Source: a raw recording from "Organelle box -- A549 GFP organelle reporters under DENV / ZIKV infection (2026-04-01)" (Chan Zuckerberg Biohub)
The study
Live human A549 lung adenocarcinoma cells, each well carrying one GFP-tagged organelle marker (SEC61B, TOMM20, EEA1 or CLTA), were imaged in 3D every 6 h on a spinning-disk confocal. For EEA1 there are uninfected, Dengue-virus and Zika-virus conditions, two wells each, so that fields can be compared across conditions.

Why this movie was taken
It is one of 17 Dengue-condition fields with this marker (wells C3, C4); this one is from well C4. It was not chosen for what it shows and may be uneventful. Left: GFP-EEA1, marking early endosomes, as a maximum projection that may not span the whole cell depth (gamma 0.7, fixed contrast, brightest parts can saturate). Right: label-free phase, one plane, same field. Scale 0.352 µm per pixel, each panel about 210 µm wide. Only 4 frames: 0, 6, 12 and 18 h after the first. Filming began a few hours after virus was added; exact delay and dose are not given. No channel reports which cells are infected. Cells can move, divide or detach unseen between frames. Bleaching, drift and focus are uncorrected.

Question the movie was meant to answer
In a well given Dengue virus, do the EEA1 signal (number, brightness, position of spots) and the cells' shape, number or spread change over 18 h, or stay the same?

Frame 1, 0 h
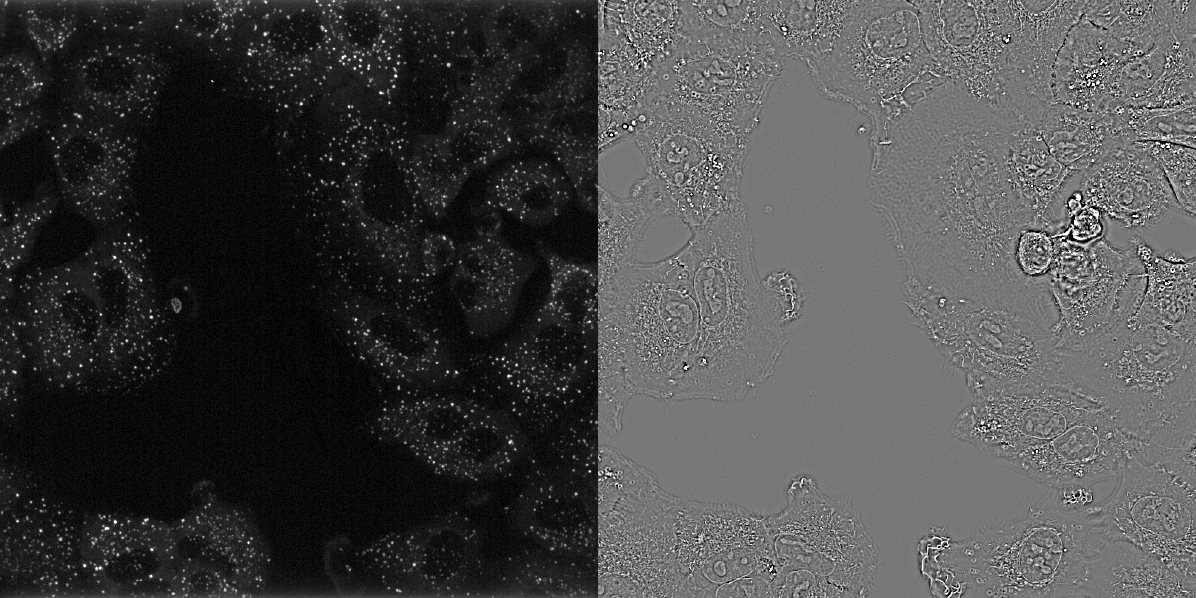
These A549 lung epithelial cells are continually taking up membrane and cargo, and GFP-EEA1 marks the early endosomes that receive them. EEA1 is a long tether recruited from the cytosol by active Rab5 and the lipid PI3P; it helps incoming vesicles dock and fuse before cargo is recycled or sent toward lysosomes. In other cells, Dengue virus has been tracked entering by clathrin-mediated endocytosis, passing through Rab5 endosomes and fusing mostly from late endosomes [PMC2592694], before replicating on ER membranes. Because virus was added hours ago, much of the first entry has probably already happened, so the movie mainly asks whether later infection remodels the endosomes or harms the cells.

For now the early endosome system looks ordinary. Most cells hold many small, separate puncta scattered through the cytoplasm and sparse over the nuclei, on a faint haze that probably includes unbound cytosolic EEA1. Spot density and brightness differ between cells; the very broad, thin cell beside the gap carries few near its free edge. Most cells are flat and adherent, with intact nuclei, around cell-free space that takes up about a quarter of the field.

Two compact cells in the right-hand group differ in state. The smoother one has EEA1 puncta around a dark nucleus, so it is probably a living interphase cell that is loosely attached or not yet spread. The blebbed, highly refractile one has only a faint patchy rim of EEA1 and is probably dying. The shrivelled body in the gap is probably cell remains. None of this identifies infected cells.

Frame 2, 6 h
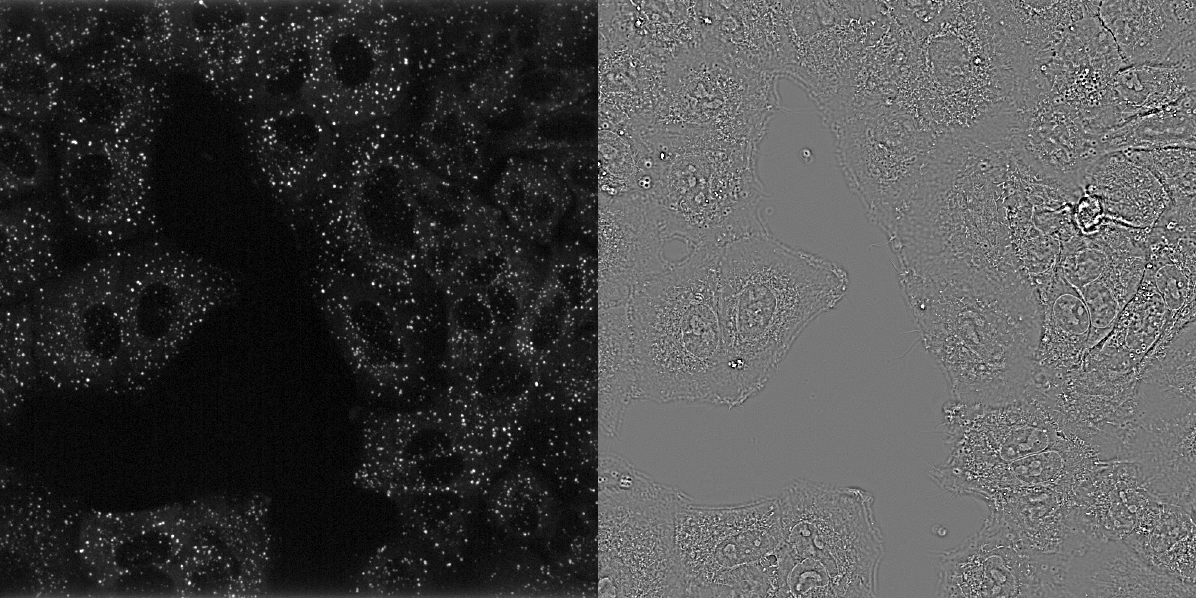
The monolayer is still healthy enough to crawl and spread, and its early endosomes keep their ordinary scattered layout. Cells have advanced on several fronts, cutting the open area from about a quarter of the field to under a fifth. The left-hand pair now pushes a blunt point into the gap, and the small opening above them has nearly closed. The right-hand margin has covered at least as much ground: its lower cells have moved in by roughly 20 to 35 µm, filling most of the wide bay beneath them. In other epithelial cells, such advance depends on actin-driven protrusion and adhesion turnover.

The compact cell that had puncta and a nucleus is gone, and flat cells with closely spaced nuclei lie nearby. Because it looked like an interphase cell, respreading is the simplest reading, though nobody saw it and division remains possible. The blebbed neighbour's position still holds a compact, highly refractile body with radiating strands, probably a dying cell pulling away from its last attachments.

EEA1 remains on many separate puncta around dark nuclei, so Rab5- and PI3P-dependent recruitment evidently continues. Typical spot brightness and apparent size are essentially unchanged, in the right-hand group as in the whole field, which gives no sign of increased endosome fusion. Nothing here is specific to Dengue.

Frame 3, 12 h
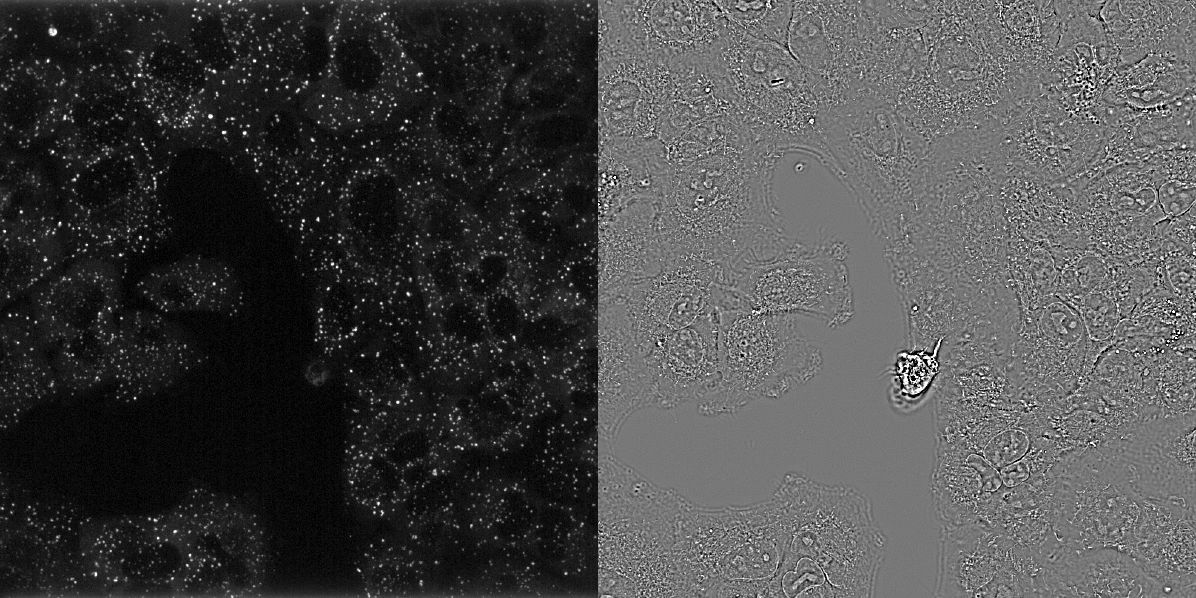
The cells keep closing the gap, and some have probably divided. Open space is down to about 13% of the field. Cells have met across its upper end, moving that margin inward by roughly 25 µm, and the right-hand group has filled the remaining bay at its lower end. Where the left-hand pair was, about four smaller cells now sit, one extending into the gap as a separate lobe. Division of both cells fits best, but neighbours could have moved in unseen.

These cells carry scattered EEA1 puncta of much the same brightness and density as before, so the likely daughters have working early endosomes. In other cells, endosomes are shared out at mitosis. One cell above the gap has a dense patch of bright puncta beside its nucleus, perhaps endosomes gathered near its centrosome, but patches this crowded occur in single cells at other times too, and most cells show no such shift.

Among the lower right-hand cells, where two large nuclei lay side by side, three now touch and two of them are small. Division, an abnormal division or overlap with a neighbour could each explain this.

The refractile body in the right-hand group is gone, and flat cells cover its site. A shrunken, refractile body now lies at the gap's right edge with only a faint EEA1 haze or ring, suggesting a dying cell without normal endosomes. It could be the earlier body, displaced, or a new casualty. Neither implicates Dengue.

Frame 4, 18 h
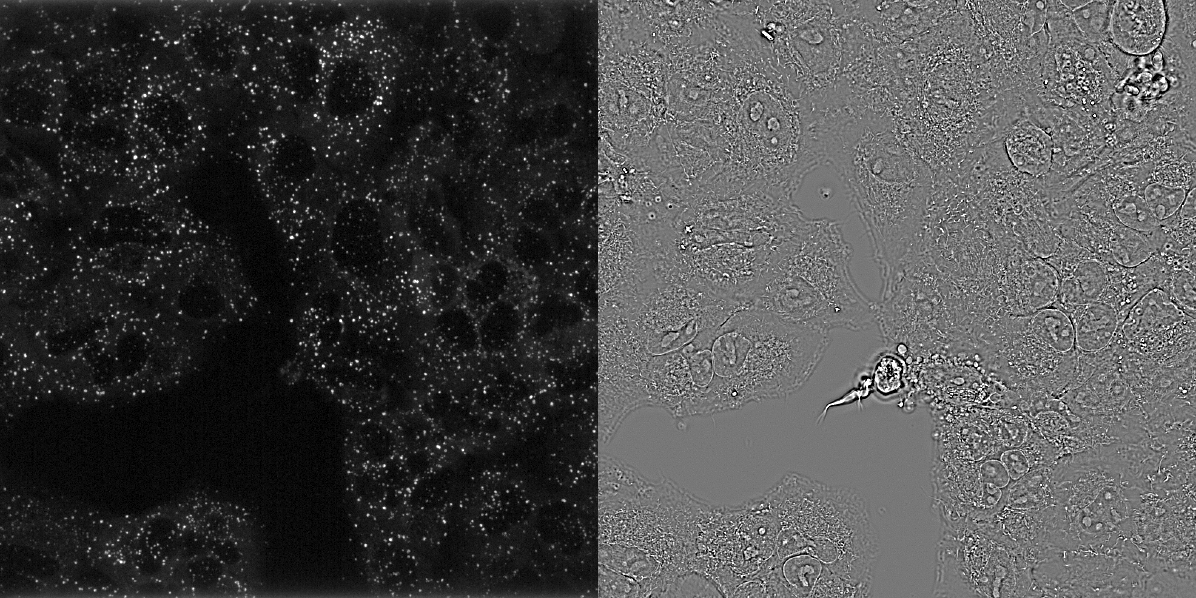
The cells keep closing the gap, now from both sides at once, leaving about 10% of the field open. The small lobed cell has spread and flattened until its thin leading edge reaches, or nearly reaches, the opposite margin, while that margin has itself moved several micrometres to meet it. Together they pinch off the upper pocket, and the notch behind the lobed cell has filled with cytoplasm. Its front holds few EEA1 puncta, probably because a thin lamella has little room for endosomes. The lower margins barely move.

EEA1 stays on separate, scattered puncta. Above the gap the puncta now surround a nucleus instead of forming one compact patch, while another cell higher up carries a new crowd of bright puncta beside its nucleus. Such gathering therefore looks like a changing state of individual cells, not a field-wide shift. Typical spot brightness and apparent size have not changed.

The shrunken body at the gap edge persists, now with a tail and nearby blebs but only a faint EEA1 haze, which supports death. At the upper right, a newly rounded cell shows an irregular band of condensed, chromosome-like bodies and no clear nucleus, so it is probably already in mitosis, near metaphase. Its EEA1 is mostly haze with few, dim puncta; some EEA1 may have left the membranes, or the projection may miss part of this tall cell. Beside it, a lumpy, refractile cluster is probably a dying cell. Over 18 h, migration and scattered cell loss are clear; a Dengue-specific endosomal change is not.

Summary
A549 cells constantly internalise membrane and cargo. Rab5 and PI3P recruit EEA1 to the early endosomes that receive them, where it tethers vesicles for fusion. Dengue is known to pass through these endosomes on its way in [PMC2592694], but nothing here marks virus.

At 0 h most cells carried scattered EEA1 puncta around dark nuclei, and flat cells bordered a wide gap. By 6 h the left-hand pair had pushed a point into the gap, the right-hand cells had filled much of a bay, and one of two compact cells, probably a living interphase cell, was gone. By 12 h about four smaller cells occupied the pair's place, probably after division, and the gap's upper end had closed. A shrunken, probably dying cell at the gap edge had only faint EEA1. By 18 h the left and right fronts had met, or nearly met. Another cell had rounded up with a chromosome-like band, probably in mitosis, beside a probable dying cell at the upper right. EEA1 stayed punctate in nearly all cells, so early endosome identity was evidently maintained while most cells crawled, spread and probably divided.

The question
The EEA1 signal stayed essentially the same. Spot density was about 67, 72, 72 and 68 per 1,000 µm² of cell-covered area at the four times, and typical spot brightness and apparent size did not change. Crowded patches beside a nucleus appeared in single cells (one at 12 h, another at 18 h), without a field-wide shift in position. Focus, bleaching and cell thickness could hide a modest change.

The cells did change: open space fell from about 25% to 18%, 13% and 10% of the field, and cell number probably rose on the left by 12 h. Compact or probable dying cells appear in every frame, without widespread death.

Three uninfected fields from two wells look similar. Their gaps also closed over 18 h (24 to 5%, 34 to 9%, 41 to 20%), and their spot densities (53 to 81 at the start, 64 to 89 at the end) overlap this field's. Density rose in those three and not here, but it rose in one of two other Dengue fields and barely changed in the other. So no Dengue effect is evident, though so few fields with unmarked infected cells cannot exclude a small one.

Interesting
1. The gap closes unevenly. The upper, left and right fronts advance, the right covering the most ground, while the lower-left group's edge stays nearly fixed from 0 to 18 h. That group may be less protrusive or more firmly anchored. The difference is clear; the cause is a guess. Test with frequent imaging of actin and paxillin.

2. The outermost few micrometres of cells facing the gap hold few EEA1 puncta, and density is back to normal about 6 µm in. Uninfected fields show the same, so this is probably a feature of thin edges, not infection. Lamellae may exclude endosomes, or simply offer little volume. Test by normalising puncta to local cell volume in full z-stacks and tracking endosomes.

3. At the lower right of the gap, two large touching nuclei at 0 and 6 h give way to three touching nuclei at 12 h, two of them small, and a cluster of small, partly lobed nuclei at 18 h. This could be a normal division, an abnormal division of a binucleate cell, or overlapping neighbours; confidence is low, and identity across 6 h gaps is unproven. Test with membrane and nuclear labels, then compare frequency between infected and uninfected wells.

4. The probable mitotic cell at 18 h shows mostly hazy EEA1 with few, dim puncta. EEA1 may partly leave endosomes in mitosis, or the projection may miss part of a tall cell; this is one cell, and a rounded cell in an uninfected field kept many puncta, though dimmer than usual. Test with full-depth stacks through mitosis.

